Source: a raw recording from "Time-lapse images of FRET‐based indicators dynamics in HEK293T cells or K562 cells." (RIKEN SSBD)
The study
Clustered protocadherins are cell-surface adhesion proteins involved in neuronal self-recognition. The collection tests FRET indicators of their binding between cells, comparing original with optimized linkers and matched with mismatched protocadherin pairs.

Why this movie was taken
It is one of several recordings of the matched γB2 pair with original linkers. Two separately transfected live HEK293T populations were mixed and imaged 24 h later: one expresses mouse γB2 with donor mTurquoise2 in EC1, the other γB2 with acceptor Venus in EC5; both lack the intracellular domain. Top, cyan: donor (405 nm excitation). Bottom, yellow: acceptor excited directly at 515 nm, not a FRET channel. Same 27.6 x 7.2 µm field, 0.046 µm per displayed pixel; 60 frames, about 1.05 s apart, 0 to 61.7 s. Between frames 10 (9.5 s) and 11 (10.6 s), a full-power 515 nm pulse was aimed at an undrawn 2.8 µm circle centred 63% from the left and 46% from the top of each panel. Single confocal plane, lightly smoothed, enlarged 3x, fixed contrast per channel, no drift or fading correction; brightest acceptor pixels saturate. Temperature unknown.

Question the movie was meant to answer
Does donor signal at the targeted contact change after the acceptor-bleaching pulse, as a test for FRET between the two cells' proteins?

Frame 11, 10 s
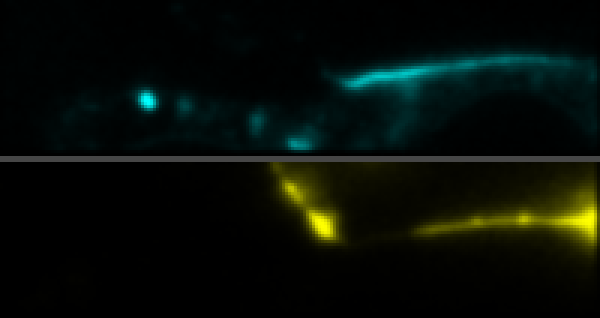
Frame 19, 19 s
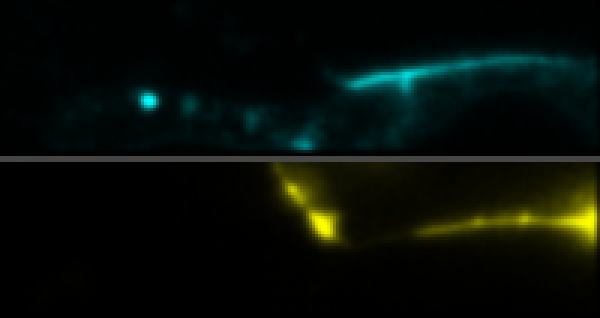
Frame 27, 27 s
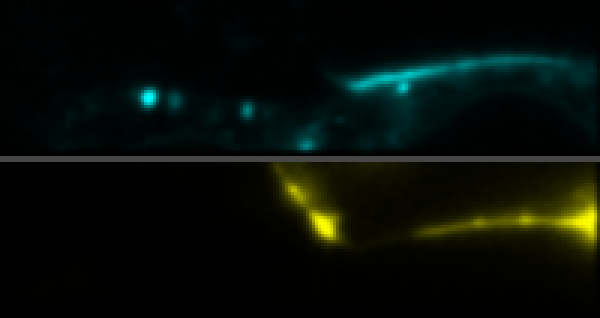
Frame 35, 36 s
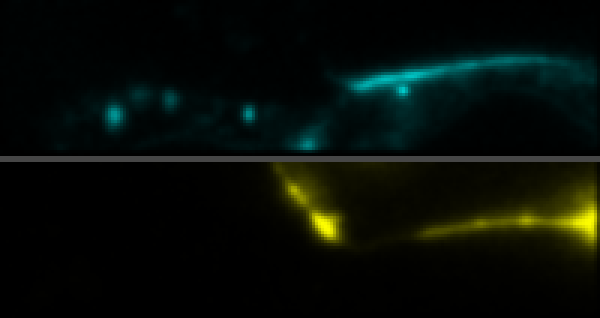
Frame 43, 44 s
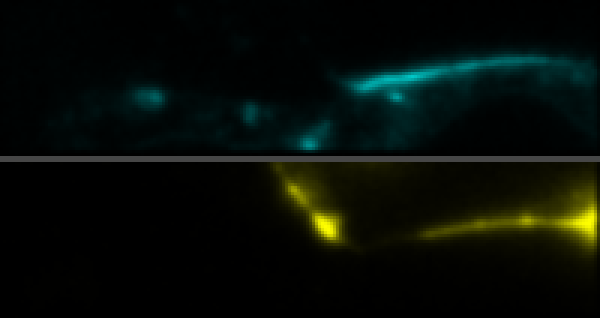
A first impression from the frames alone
The donor gain fades within a minute although the acceptor never returns. Seen: mTurquoise2 rises about 14% right after the pulse, is about 12% up at 19-27 s, about 10% at 36 s, a few percent at 52 s and near baseline at 61 s, while Venus stays missing. The farther contact does not look obviously dimmer by the end, so uniform donor fading is not a clear explanation. Freed donors should stay unquenched, so a second process must act locally. Inference: unquenched donors may bleach faster than FRET-protected ones; donor protein may leave the stretch as the contact end draws back; focus may shift; or part of the gain may be reversible light-driven donor brightening that relaxes. The last option would weaken the FRET reading. The linker dependence across companion recordings argues that it is not the whole effect.

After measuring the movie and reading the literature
Fading FRET signal: largely a moving contact
In this one movie the donor brightening after acceptor bleaching seems to vanish within a minute, but largely because the contact retracts and blurs inside a fixed measuring area; in five of five other movies given the same kind of pulse, the brightening lasts when the contact is followed.

Two cells carrying matched protocadherins meet along a thin contact. Bleaching the acceptor on one stretch should brighten the donor there for good unless acceptor returns or donor is lost. The first reader saw the brightening fade within a minute and suspected, among others, reversible photophysics.

What cannot be tested comes first: there is no donor-only pulse, no mismatched pair, no lifetime and only one confocal plane. The fade concerns one contact in one movie.

It is real in a fixed region. In the authors' 20-pixel circle the donor goes from 1.12-1.14 to 0.96 by the end while Venus stays near 0.2. The far contact hardly changes, though its own Venus fades, so dequenching may mask some donor loss there (inference).

But the contact does not stay put. Its donor tip draws back about 0.5 µm, the line sinks, and the ridge broadens locally. Followed with the tip, the interior keeps 87-110% of its gain in wide windows, also when the edge threshold is scaled to current brightness. The same code, given synthetic movies with a true fade, reports only 11-16% kept, so tracking does not manufacture persistence. Sliding the post-pulse image along the measured motion at constant brightness gives 1.129->0.943 in the circle, close to the real 1.122->0.959.

Several measurements go against this. Rigid tracking still leaves a fade, 1.140->1.034, larger than in any companion. Narrow windows keep under half. Acceptor-derived motion alone accounts for about 45% of the drop, and with that smaller shift little may survive. The total over the shortening segment falls to 0.995-1.04, and a donor spot forms below it. Some donor may truly leave, or the membrane may tilt.

The companions argue against photophysics. Under the same kind of pulse, 5 of 5 opened keep their gain when tracked: 1.11-1.14 in three original-linker movies, 1.37 and 1.32 in two optimized ones. One (190222_07) does fade in a fixed circle, keeping 36%. Relaxing donor brightening or faster bleaching of freed donors should show in all. Lasting photoactivation, known for other cyan proteins (PMC3072413), is not excluded.

Projection and averaging cannot produce the fade, since these are single-plane frames; but a single plane and a fixed, untracked region can, and light smoothing cannot. The source (PMC8593154) uses ten frames either side of the pulse, so its 14.1% is barely touched; this movie gives 12.1%. The nearest known work, AccPbFRET (PMC2571114), already shows that a few pixels' shift turns 14.6% into 5.7%.

Verdict: largely a measurement artefact of a moving contact, with an unresolved minor local loss; low interest.

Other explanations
1. Genuine local donor loss from the bleached contact (retraction, lateral exit, internalisation into the spot beneath): about 15% as dominant, probably a contributor. For: total falls; donor tip moves about 2 px more than the acceptor blob; rigid-tracked fade exceeds all five companions. Against: wide-window area nearly conserved with tip tracking; single plane.

2. Local tilt or focus change of the tip region as the dominant cause: about 10%. For: local broadening with unchanged far width. Against: nothing decisive; no z data. Whole-field focus drift is unlikely, because the far contact keeps width and brightness.

3. Reversible light-driven donor brightening that relaxes: about 3%. For: CFP and Cerulean brighten 10-15% after YFP-wavelength light (PMC3072413). Against: 5 of 5 companions keep the gain, and its size scales with linker (author-like E 10.9-14.1% in 4 original-linker, 23.4-30.1% in 2 optimized movies). Lasting photoactivation is untested.

4. Freed donors bleach faster: about 2%. Donor-rich, acceptor-poor membrane lost about 1% and 6% in the two companions where it could be measured; E of 12% raises the rate by about 14%, so below 1% extra (inference).

5. Uniform donor fading: <1% as main cause; far contact 0.97-1.015, with the dequenching caveat.

6. Returning Venus re-quenches: <1%; core Venus 0.159->0.157.

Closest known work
Nearest: PMC2571114 (AccPbFRET; passages read). Same: sample shift corrupts acceptor-photobleaching FRET; a few pixels' shift gave 5.7% against 14.6% registered; it also corrects for donor bleaching. Differs: before/after image pairs in another system. Left as new: only this instance, a one-minute apparent loss from a retracting protocadherin contact.
PMC8593154 (source; passages read): same constructs and assay; no discussion of the fade in what I read.
PMC3072413 (passages read): CFP and Cerulean brighten 10-15% after YFP-wavelength light; bears on rival 3; mTurquoise2 and relaxation in the dark not seen in the passages read.
PMC6338835 (only the abstract passage was returned): donor photoswitching is slower with an acceptor; a lead only.

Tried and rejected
- Fixed-column line integrals suggested a return to baseline; the loss was concentrated at x=112-119, the retracting tip.
- Wide windows including x=133-137 exaggerate persistence (up to 1.44) because of the donor spot beneath; tip-side segments used instead.
- Rigid tracking misses the extra tip movement and leaves a fade; reported, not discarded.
- Absolute edge threshold could be circular; repeated with a relative threshold, same result.
- Acceptor-only motion explained about 45% of the fixed-circle drop.
- 'Donor without acceptor' mask in the main movie is moving vesicles (0.39), unusable.
- Venus photoconversion test in acceptor-rich, donor-poor bleached pixels: 10.09->9.57 in main; rises in 4 of 4 companions with enough pixels, largest 13.47->17.93; may be blurred contact signal, so inconclusive.
- A sixth companion could not be opened.

